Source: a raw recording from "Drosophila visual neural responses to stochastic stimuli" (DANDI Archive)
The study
The authors image neurons of the motion-detection circuit in the optic lobe of living fruit flies by two-photon microscopy during visual stimulation. They alter ion channel expression in single cell types to ask how the timing of inputs to the direction-selective T4 and T5 cells affects speed tuning.

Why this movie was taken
It is one of many recordings in the collection, from a female control fly with no manipulation listed (Mi1_GC6f). Mi1 neurons, excitatory medulla inputs to T4, carry GCaMP6f, which brightens as calcium rises. There is one grey fluorescence panel; no structure is labelled. The clip covers 0 to 59.69 s (195 frames, about 0.31 s apart, each averaging 4 raw frames), from the first 780 of 11368 raw frames. Times assume 13 Hz; a series header says 3 Hz, taken to be an error. The stimulus during this clip is not stored, and the scale is not recorded. Frames appear already motion-corrected, so black margins and jumps may be artefacts; 7 strongly shifted raw frames were moved back. Smoothing is 1 px and contrast is fixed. Horizontal stripes or uniform flicker are probably stray stimulus light. The clip was not chosen for its content and may be uneventful.

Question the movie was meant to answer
How, if at all, does calcium fluorescence in Mi1 neurons of a control fly vary over time during a visual stimulation session, and where?

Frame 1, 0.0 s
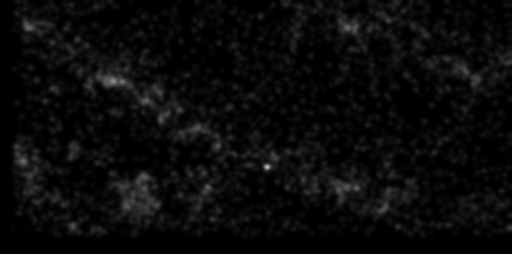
Mi1 neurons sit one per column in the fly's medulla, so together they form a retinotopic sheet. From other work, each gets its main input from the lamina neuron L1, which signals light decrements through glutamate. The sign is inverted by glutamate-gated chloride channels together with GABAergic inhibition spread over several synapses (PMC6845231), so Mi1 depolarizes to brightening. Mi1 arborizes in layers M1 and M5, its axon ends in M9-10 (PMC5991427), and in M10 it excites T4 dendrites through acetylcholine. T4 compares this input with neighbouring inputs of different timing to compute direction, so Mi1's kinetics help set speed tuning. This control fly gives the unmanipulated behaviour: GCaMP6f should brighten when depolarization opens voltage-gated calcium channels, lagging somewhat behind voltage.

At the start, the Mi1 processes are faint, which fits low resting calcium, though one frame cannot separate calcium level from indicator expression. The brightest neurites form a broken band of patches, probably the M9-10 terminals of neighbouring columns, and a fainter second row is probably their M5 arbors: other control flies show the same two rows, joined by axons that end in the band. A broad, rounded patch lies beyond the band on the side away from the second row. It is unlikely to be an Mi1 soma, because medulla somata lie in the cortex outside M1, and may be other labelled or obliquely cut neurites. The dark tissue between presumably holds unlabelled neurons and glia. Single bright specks are at the level of photon noise, so no response can be assigned yet.

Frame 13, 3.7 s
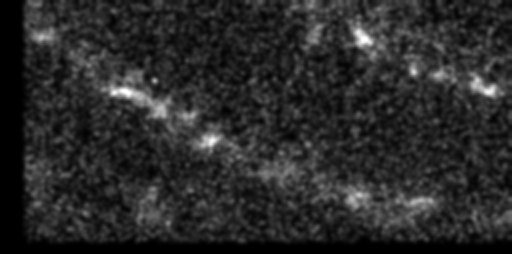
Mi1 terminals in many columns probably take up calcium together here, after about three seconds with no rise. From 0 to 3.1 s the processes stay faint, if anything dimming slightly. By 3.7 s, within about 0.6 s, GCaMP6f brightens along the diagonal band and in a second row beyond it, where separate hot spots suggest individual columnar arbors in another medulla layer.

The dark tissue between the rows also brightens, probably from stray stimulus light, so part of the rise is not calcium. However, the diffuse patch below the band hardly gains over its surroundings, which argues against a simple gain change and suggests it is not a strongly responding arbor. A screen switching on would explain both effects: L1 input falls, inhibition of Mi1 is relieved, and depolarization opens calcium channels. The stimulus is not recorded, and a focus shift could also sharpen the terminals, so whether the rise persists or decays matters.

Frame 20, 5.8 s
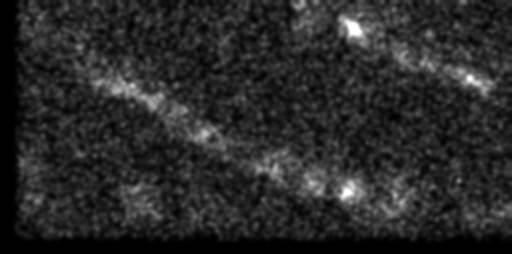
Mi1 terminals complete one calcium transient and begin another, apparently following changes in light. GCaMP6f peaks near 4.0 s across both rows and is already falling at 4.3 s while the dark tissue still glows, so the response may be partly transient. By 4.9 to 5.2 s that glow is gone and the terminals are faint, as expected if darkness reactivates L1, glutamate inhibits Mi1 and calcium is cleared.

The order of the next rise is informative: at 5.5 s the background brightens while the terminals remain faint, and only by 5.8 s do they brighten. If the background is stray screen light, this short lag fits synaptic delay plus calcium and indicator kinetics. The diffuse patch stays nearly constant, making the focus shift suggested earlier less likely. The second rise favours different columns, with the stretch nearest that patch weaker than at 4.0 s; this could reflect spatial stimulus structure or an incomplete rise.

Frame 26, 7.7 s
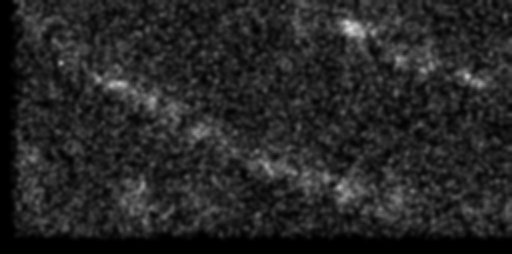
Mi1 terminals complete a second calcium transient and start a third, so the population appears to be driven by light that rises and falls every two seconds or so: rises appear near 3.7, 5.8 and 7.7 s. GCaMP6f peaks at 6.2 s in both rows as discrete columnar hot spots. The second row and the far half of the band nearly match their first peak, but the stretch nearest the rounded patch reaches only about half of it. Its weakness at 5.8 s was therefore not just an incomplete rise; adaptation after the first flash, or a small change of focus, could explain it.

At 6.8 s the background glow has gone but the terminals remain above the dark tissue, and they fade to a trace by 7.1 to 7.4 s. This tail cannot be stray light; it probably reflects calcium extrusion and buffering plus slow indicator unbinding as L1 inhibition returns. At 7.4 s the background returns first, repeating the earlier lag, and terminals follow by 7.7 s. The rounded patch stays visible in darkness with little modulation, so it is real fluorescence, probably weakly responsive or other labelled neurites.

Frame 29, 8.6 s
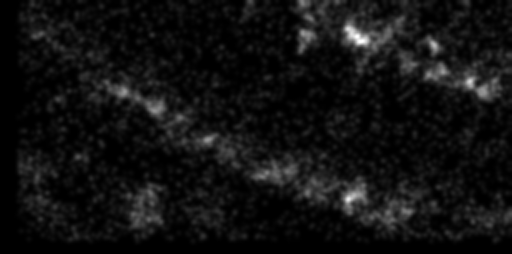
Mi1 terminals go through a third calcium rise, and at 8.6 s they are still loaded although the light has probably just gone off. GCaMP6f climbs from the weak start at 7.7 s to bright columnar hot spots in both rows by 8.0 s and stays high across the second row and the far half of the band at 8.3 s. Then the background glow vanishes, but the terminals still stand well above the dark tissue. With the stray light subtracted, most arbors have already lost roughly a third to a half of their response within this 0.3 s frame. L1 inhibition has therefore probably returned quickly, with calcium clearance and indicator unbinding taking a few tenths of a second.

The strongest hot spot again lies in the second row, suggesting a stable difference in calcium influx, indicator level or focus between arbors. A thin process becomes visible beside it at 8.0 s, pointing from that row toward the band; it could be an Mi1 axon linking the two layers. Hot spots sharpen and blur between frames, so small movements limit column-by-column comparison.

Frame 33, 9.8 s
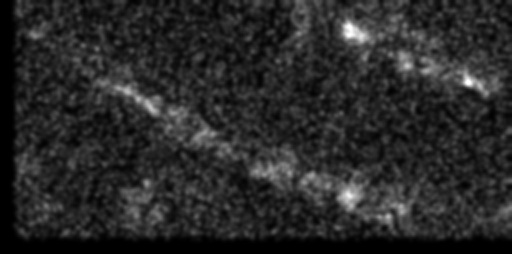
Mi1 terminals clear their calcium in the dark and then start a fourth transient, so the roughly two-second rhythm continues with rises near 3.7, 5.8, 7.7 and 9.8 s. The decay is unusually clean here. From 8.6 to 9.2 s stray light is absent throughout, yet GCaMP6f in both rows falls steeply by 8.9 s and to a trace by 9.2 s, while the diffuse patch barely changes. Calcium extrusion and indicator unbinding therefore probably take a few tenths of a second once L1 inhibition returns. The strongest second-row arbor remains visible longest, perhaps only because it started brightest.

At 9.5 s the background glow returns while most terminals are still weak, and by 9.8 s hot spots reappear in both rows at largely the same sites. That repeated lag probably reflects calcium build-up and indicator kinetics more than synaptic delay. One end of the band stands out first at 9.5 s, but focus could explain this.

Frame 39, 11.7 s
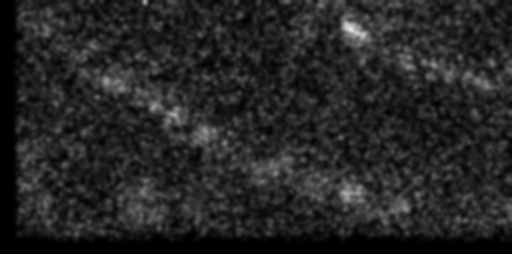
Mi1 terminals complete a fourth calcium transient and begin a fifth, so the cycle still takes about two seconds. GCaMP6f peaks in both rows at 10.2 s and is lower by 10.5 s, although some of that drop may be light going off partway through the averaged frame. Once the background is dark at 10.8 s, the arbors remain clearly loaded, then fade by 11.1 s, repeating the slow clearance tail.

At 11.4 s the background partly returns while most arbors reach their weakest level, so calcium or calcium-bound indicator is still falling as the probable light step arrives. By 11.7 s both rows recover, led by the strongest second-row arbor. The second row and the far half of the band still rise about as much as at 4.0 s, which argues against general adaptation or bleaching so far. The band nearest the rounded patch reaches only about 40 per cent of its first peak, a loss present since the second transient. The rounded patch rivals the band at 11.1 s because it barely decays, fitting a compartment with little calcium influx.

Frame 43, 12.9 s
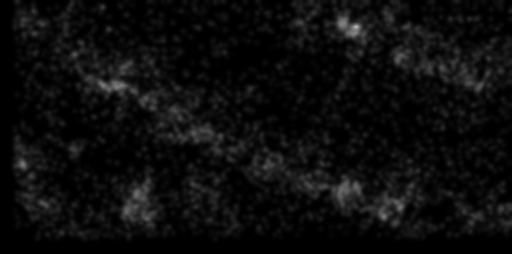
Mi1 terminals complete a fifth calcium transient with the usual timing, and this cycle shows the response holding up while the light is probably on. GCaMP6f rises sharply in both rows from 11.7 to 12.0 s and stays about as high at 12.3 s under a similar background glow. That plateau weakens my earlier suggestion that the response is partly transient. Depolarization and calcium entry probably continue while L1 inhibition is relieved, although slow indicator unbinding could hide some decline.

Once the glow disappears at 12.6 s, the arbors remain loaded, then dim further by 12.9 s, consistent with calcium clearance. An arbor toward one end of the band now rivals the strongest second-row site at its peak but loses most of that gain in the dark, so its brightness mainly reflects calcium rather than high resting fluorescence. The rounded patch decays little and by 12.9 s matches much of the band, again fitting a weakly responsive compartment.

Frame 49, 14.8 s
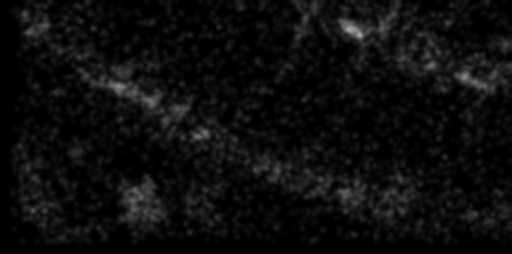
Mi1 terminals clear their fifth calcium load and complete most of a sixth cycle, still rising about two seconds after the previous rise. GCaMP6f falls to a trace in both rows by 13.2 s. At 13.5 s the background glow returns before most arbors recover; even the strongest second-row arbor is barely distinguishable, so its usual brightness is probably mostly calcium, though defocus may contribute. Both rows rise by 13.8 s, and that arbor peaks at 14.2 s. The glow is only partial at 14.5 s, as if the light ended within that averaged frame, and in darkness at 14.8 s the arbors remain loaded while the rounded patch has hardly changed.

At 14.5 s, thin processes extend from two neighbouring second-row arbors away from the band, probably Mi1 axons of adjacent columns. Another neurite beside the strongest arbor is faintly visible even at 13.2 s, so its coming and going probably reflects focus as well as calcium. This peak is weaker than the fifth, by about 40 per cent in the far half of the band and 20 per cent in the second row. The arbors also look blurred at 14.2 s, so focus loss could account for this as well as adaptation.

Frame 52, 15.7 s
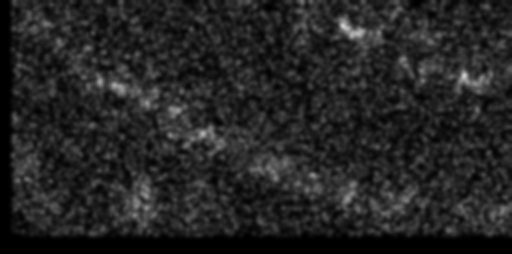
Mi1 terminals finish clearing their sixth calcium load and begin a seventh rise. Rises from 3.7 to 15.7 s now span six cycles in 12 s, so the drive repeats every 2.0 s to within the sampling, as expected of a periodic stimulus rather than spontaneous activity. The background glow lasts about 1.0 s in each completed cycle, which suggests light on for half the period. GCaMP6f dims in both rows in the dark by 15.1 s, and at 15.4 s, as a slight background glow returns, the second-row arbors nearly disappear, though defocus probably adds to this.

By 15.7 s, under the full glow, hot spots stand out again in both rows but most have regained only about half of their previous peak. The rise is thus still under way one frame into full light, as expected when voltage-gated entry and indicator binding take a few tenths of a second to build. The rounded patch gains little beyond the glow, again fitting weak calcium influx. A short thin neurite appears between two second-row arbors, but a small focus shift could explain it.

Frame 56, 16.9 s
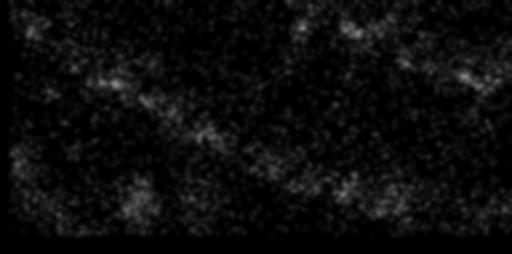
Mi1 terminals complete the rise and plateau of a seventh calcium transient and begin clearing it, but more weakly than in the early cycles over much of the sheet. GCaMP6f climbs along the whole band and the second row by 16.0 s and remains high at 16.3 s under a similar background glow, so calcium entry probably continues while L1 inhibition is relieved. At 16.0 s the band is almost continuous, as expected if neighbouring columns with abutting arbors are driven together. Compared with 4.0 s, the rise is about a third as large in the band nearest the rounded patch, a little over half in the far half of the band and two thirds in the second row, while the outermost second-row arbor has not weakened. Adaptation or slow focus drift could both contribute.

The two brightest second-row arbors do not peak together: one is strongest at 16.0 s, the other at 16.3 s. This could mean different response timing between columns, but the arbors between them also tighten from diffuse patches into compact spots, so a small focus shift is more likely.

With the glow gone at 16.6 s, both rows remain loaded, then dim by 16.9 s, consistent with calcium extrusion and indicator unbinding. The rounded patch barely changes, again fitting weak calcium influx there.

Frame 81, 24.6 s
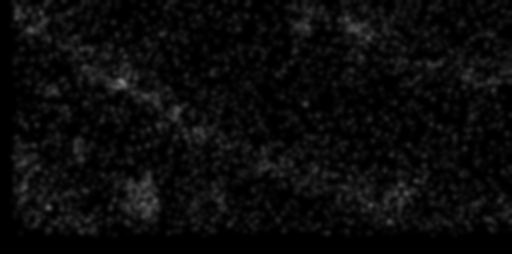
Mi1 terminals fall back to low calcium and stay there, so the two-second rhythm stops after the seventh transient. GCaMP6f has lost most of its remaining signal in both rows by 17.2 to 18.2 s and stays near that level through 24.6 s. Another cycle would have put 18.2 and 22.2 s close to a peak, yet the arbors are faint at both times and the bright background glow is missing too. The flash train has therefore probably ended, rather than the neurons fatiguing. With little light on the screen, L1's glutamate should keep Mi1 inhibited and its calcium channels mostly closed.

This quiet period supports the earlier view that the transients were evoked, since no spontaneous event of similar size appears in any frame. The arbors keep a dim trace, strongest in one stretch of the band and unevenly in the second row, from resting calcium and indicator level. The rounded patch is almost unchanged and now matches or outshines most terminals, again fitting a compartment with little evoked calcium influx. From about 23 s the darkest tissue brightens by a few per cent of the former glow, perhaps because a little stimulus light is returning.

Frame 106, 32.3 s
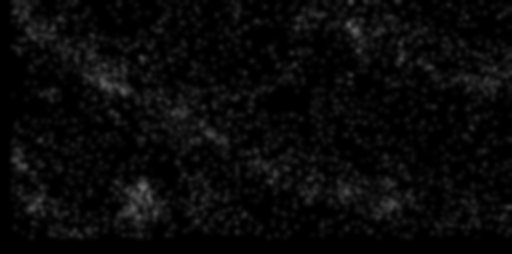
Mi1 arbors in a few neighbouring columns load strongly with calcium while most of the sheet stays quiet, unlike the earlier population-wide transients. GCaMP6f rises first in the outermost patch of the band at 24.9 to 25.2 s, then in the two band clusters next to it, and reaches the outermost second-row arbor by 25.5 s. That arbor saturates the display at 25.5 to 25.8 s, and its two inner neighbours follow at 25.8 to 26.2 s, so the response spreads inward over about half a second. A thin process, probably an Mi1 axon, runs from the brightest arbor toward the band, as expected if two layers of the same columns respond. By 27.1 s only a small residue remains, and the arbors are near resting level from 28.3 to 32.3 s.

The rounded patch and the rest of the band hold steady, making a whole-field focus shift unlikely. A faint glow spreads evenly over even the darkest tissue from about 23 to 29 s, roughly a tenth of the flash glow, starting before the calcium and outlasting it. It is probably stray light from a small bright stimulus, which crossing these columns' receptive fields would lift L1 inhibition locally; spontaneous activity is now less likely.

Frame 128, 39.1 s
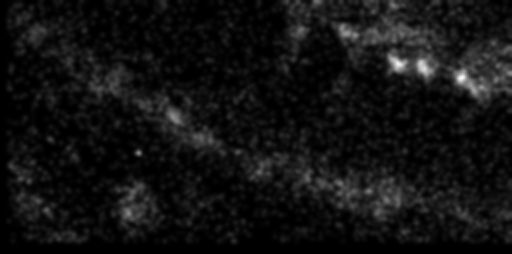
Mi1 neurons in different columns take up calcium one group after another, as expected if a moving bright edge or bar crosses their receptive fields. From 32.3 to 37.5 s both rows stay near resting level. At 37.8 s GCaMP6f starts to rise along the inner half of the band, which peaks at 38.2 s, and the innermost second-row arbor follows, peaking at 38.5 s with a thin process, probably its axon, toward the band. The second-row arbors outside it then rise in turn, between about 38.4 and 39.0 s. By 39.1 s the inner half of the band has mostly dimmed, three compact outer second-row arbors are bright, and the band facing them is beginning to load.

Retinotopy would turn stimulus motion into such an orderly outward shift, each column depolarizing as L1 inhibition lifts locally and then clearing its calcium. A faint, even glow, again about a tenth of the flash glow, builds in the darkest tissue from about 35 s, before any arbor responds. That is probably stray light from a stimulus that entered the screen before reaching these receptive fields, and it makes spontaneous activity unlikely. The rounded patch brightens slightly with the inner band at 38.2 s, and a focus change may sharpen the second row.

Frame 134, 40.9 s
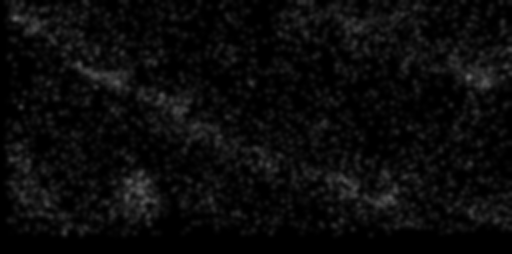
Mi1 neurons continue the localized response into different arbors, then clear their calcium within about a second. In the second row, the two inner arbors are already fading by 39.7 s while the outermost intensifies through 39.4 to 39.7 s, so the response shifts outward. In the band, GCaMP6f rises in two clusters and a patch farther out, peaking around 39.7 to 40.0 s. By 40.6 s most of the signal is gone, and at 40.9 s only traces remain, consistent with calcium extrusion and slow indicator unbinding.

At 39.4 s a thin process, probably an Mi1 axon, runs from the outermost second-row arbor toward the far band patch, and both are bright, supporting one column sampled in two layers. The inner band clusters peak later than the inner second-row arbors, perhaps because the oblique section cuts different columns; layer-specific kinetics or focus could also contribute. This sequence strengthens the moving-stimulus explanation, although the band shows no simple sweep. The rounded patch stays steady.

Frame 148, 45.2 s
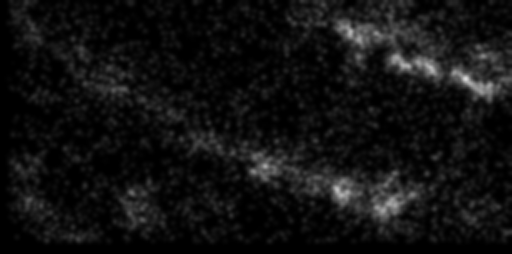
Mi1 neurons in a contiguous block of columns load with calcium almost together, after nearly four seconds of rest. From 41.5 to 44.9 s, GCaMP6f stays near baseline in both rows, so no response recurs. By 45.2 s, within one frame, at least three neighbouring second-row arbors light up as a nearly continuous chain, along with three clusters in the half of the band facing them. The other half of the band stays faint.

This joint rise in two layers again fits the same group of columns being depolarized as L1 inhibition lifts. The near-synchrony differs from the outward shift at 39 to 40 s. A bright bar or edge lying along this row of receptive fields, or crossing them quickly, would probably produce it, but one frame cannot tell these apart.

The dark tissue gains only a few units, far below the early glow, arguing against full-field flashes. The tissue shifts slightly and the rounded patch dims a little, so focus may contribute, but a local rise this large is probably mostly calcium.

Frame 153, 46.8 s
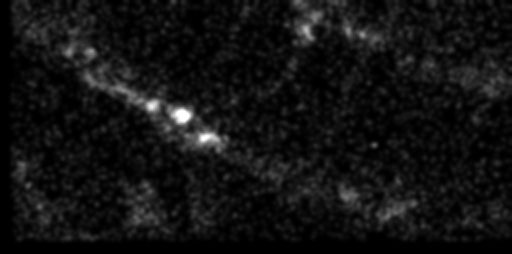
Mi1 neurons in one block of columns peak and clear their calcium while neighbouring columns take over, in the opposite order to 38 to 40 s, when the inner half of the band led. GCaMP6f jumps by 45.5 s in the second-row arbors and the facing band clusters, then falls over about a second to traces by 46.8 s: fast entry, then slower extrusion and indicator unbinding. Thin processes, probably Mi1 axons, run from two second-row arbors toward the band and fade with them, so their visibility here probably reflects calcium more than focus.

The inner half of the band, quiet until 46.2 s, starts to rise at 46.5 s and forms bright columnar hot spots by 46.8 s. The innermost second-row arbor, just beyond the first block, brightens too, so the shift goes the same way in both layers, about 1.3 s behind the first block. A faint, even glow of the dark tissue builds through both responses instead of flashing with each, which favours one bright bar or edge crossing the retinotopic map over separate flashes. The rounded patch stays near or slightly below its resting level, arguing against a whole-field focus change.

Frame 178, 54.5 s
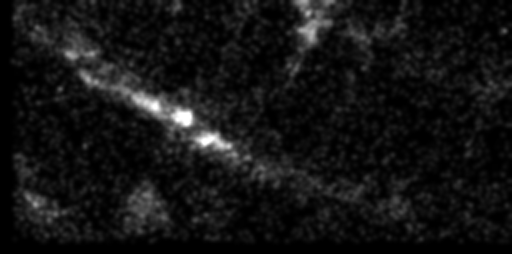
Mi1 neurons in the columns that took over at 46.8 s clear their calcium within about a second, rest, and then load again. GCaMP6f in this half of the band falls to traces by 48.0 s and stays near baseline through 53.8 s. It begins to rise at 54.2 s and by 54.5 s it is bright again, with hot spots at nearly the same sites and more continuous signal between them. These columns have therefore recovered fully and probably share one stimulated patch of visual space as L1 inhibition lifts.

The innermost second-row arbor brightens too, the same one that rose with this half of the band at 46.8 s, with a thin process, probably its axon, pointing toward the band. The next arbor, which held only a decaying residue at 46.8 s, stays faint, as does the far half of the band, so the same set of columns is active again. The faint, even glow fades by about 49 s and returns from about 52 s, roughly two seconds before the calcium, as expected if a bright object appears on the screen before it reaches these receptive fields. The rounded patch brightens by about 40 per cent with these columns, so it may respond weakly to the same stimulus, though focus could contribute.

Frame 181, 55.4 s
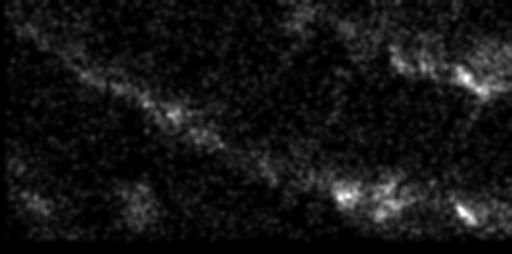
Mi1 neurons hand activity from one half of the band to the other within about a second, in the reverse order of the 45 to 47 s event and the same order as at 38 to 40 s. In the first block of columns, GCaMP6f is near its peak at 54.5 to 54.8 s, then falls steeply by 55.1 s and to a residue by 55.4 s, as extrusion and indicator unbinding outpace calcium entry. Over the same frames the far half of the band begins to rise at 55.1 s and forms bright hot spots by 55.4 s. The second row follows the same order: its inner arbor fades as the outer arbors load.

The matching reversal in both layers fits a bright edge or bar now crossing the retinotopic map the opposite way, lifting L1 inhibition column by column, though ordered flashes remain possible. Within the second block, the outermost band arbor is already the clearest at 55.1 s, so the shift is not a smooth sweep. The rounded patch, up by nearly half at 54.8 s, returns to its resting level by 55.1 s as the first block clears, so it probably contains weakly responding neurites sharing that block's drive. Focus cannot easily explain opposite changes in the two blocks.

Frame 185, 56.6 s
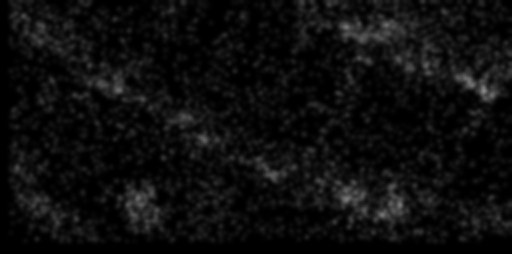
Mi1 neurons in the far block of columns reach their calcium peak and clear it within about a second, and the order within the block runs inward. GCaMP6f in the outermost band arbor is highest at 55.4 s and fading by 55.7 s, just as the two clusters inside it surge and hold through 56.0 s. In the second row the outer arbor is strongest at 55.7 s, the innermost of the block at 56.0 s. This agreement between layers favours a real difference in timing between columns, but it counts against my earlier reading of a single edge sweeping outward. The faint glow fades smoothly here without a second rise, so it gives no sign of a separate flash; a differently oriented path or a more complex pattern seems more likely.

Both rows then drop steeply by 56.3 s and to traces by 56.6 s, consistent with extrusion and indicator unbinding once L1 inhibition returns. Thin processes, probably axons and arbor branches, fade along with them. The rounded patch stays within the noise of its resting level, so a focus shift is not needed to explain the decline.

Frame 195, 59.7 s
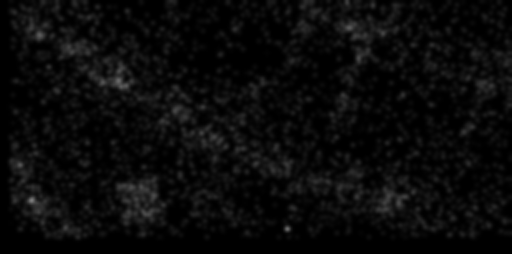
Mi1 neurons clear the last of the evoked calcium and return to rest, with no new event through 59.7 s. GCaMP6f in the second row, still visible at 56.6 s, drops most of the way by 57.2 s and then drifts down to barely detectable. This fits extrusion and indicator unbinding nearly finishing within about a second once L1 inhibition returns. The band keeps its dim trace and the rounded patch holds steady, so resting signal differs between compartments, through indicator level or focus. The faint glow is gone as well.

At 57.5 s thin neurites, probably axons, appear between the second row and the band although the arbors are quiet. Focus therefore affects their visibility more than I allowed at 46.8 s.

Over the minute, this control fly's Mi1 population gave seven joint transients two seconds apart, weaker in the later ones over much of the sheet, then four brief responses passing through groups of columns, separated by seconds of quiet. The strongest of these exceeded the first flash response in much of the sheet and resting traces persist, so bleaching looks modest, but without the stimulus record, motion remains an inference.

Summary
Mi1 neurons form a retinotopic sheet. From other work, brightening relieves L1-driven inhibition, through glutamate- and GABA-gated chloride channels at several synapses (PMC6845231), so Mi1 depolarizes, calcium enters and its terminals excite T4. From 0 to 3.4 s the arbors in both rows, probably M5 and M9-10, stayed near rest. From 3.7 to about 17 s, GCaMP6f rose in most visible columns together seven times, two seconds apart, while a background glow, probably stray stimulus light, was on for about 1 s in each cycle, often starting one frame earlier. Arbors stayed loaded after the glow ended and cleared with a half-time near 0.3 s, as expected from calcium extrusion and indicator unbinding. The rise weakened after the first cycle in the inner half of the band, and in the last two cycles over much of the rest. From 17.5 to 24.6 s the sheet was quiet. Groups of columns then responded in succession four times, at 25-26, 38-40, 45-47 and 54-56 s, each within a faint, even glow about a tenth as strong as the flashes that began before the calcium. Rest returned by 59.7 s. A bright bar or edge crossing the receptive fields would probably explain these later events.

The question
The movie answers this partly. Mi1 calcium clearly varies, first as joint transients across both rows (3.7-16.9 s; 9.8 s shows a rise, 16.9 s the loaded arbors in darkness), then as events passing through column groups. At 38.2 s the inner half of the band is bright, and by 39.7 s the outer second row and far band have replaced it; at 45.2 s the second row and the facing half of the band are bright while the other half is faint; 0.0 and 59.7 s show rest. Signals persisting after the glow and opposite changes in different columns argue against stray light or focus alone, and the faint glow during the local events argues against spontaneous activity. Without the stimulus record, neither motion nor tuning can be established, glow inflates the early brightness unless it is subtracted, the brightest arbors saturate, and sampling of 0.31 s limits kinetics.

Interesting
1. Column blocks were active in one order at 38-40 and 54-56 s and in the opposite order at 45-47 s, in both rows. At 38-39 s the second row lit from inner to outer arbors over about a second. An edge sweeping each way could do this, but the inward order within the last block fits poorly. Confidence in the block order is high, in motion moderate. Mapping each arbor's receptive field and aligning it to stimulus logs would test it.

2. The seven joint transients ran down unevenly: by the seventh the rise was about a third of the first in the inner half of the band, a little over half in the far half and two thirds in the second row. Strong local responses later rule out bleaching as the main cause. Mi1 may adapt to repeated flashes, or focus may have drifted. Confidence in the weakening is fairly high, in adaptation low. Repeating the flashes with a calcium-insensitive marker to track focus would separate these.

3. The rounded patch kept a resting signal and changed little, yet brightened by about 40 per cent with the inner half of the band at 54.5-54.8 s. It lies beyond the band, away from where Mi1 somata should be, so it may be neurites of other labelled cells or an obliquely cut, weakly responsive compartment. Confidence in weak modulation is fairly high, in identity low. A membrane marker with a z-stack would identify it; potassium depolarization would test whether its calcium can rise.

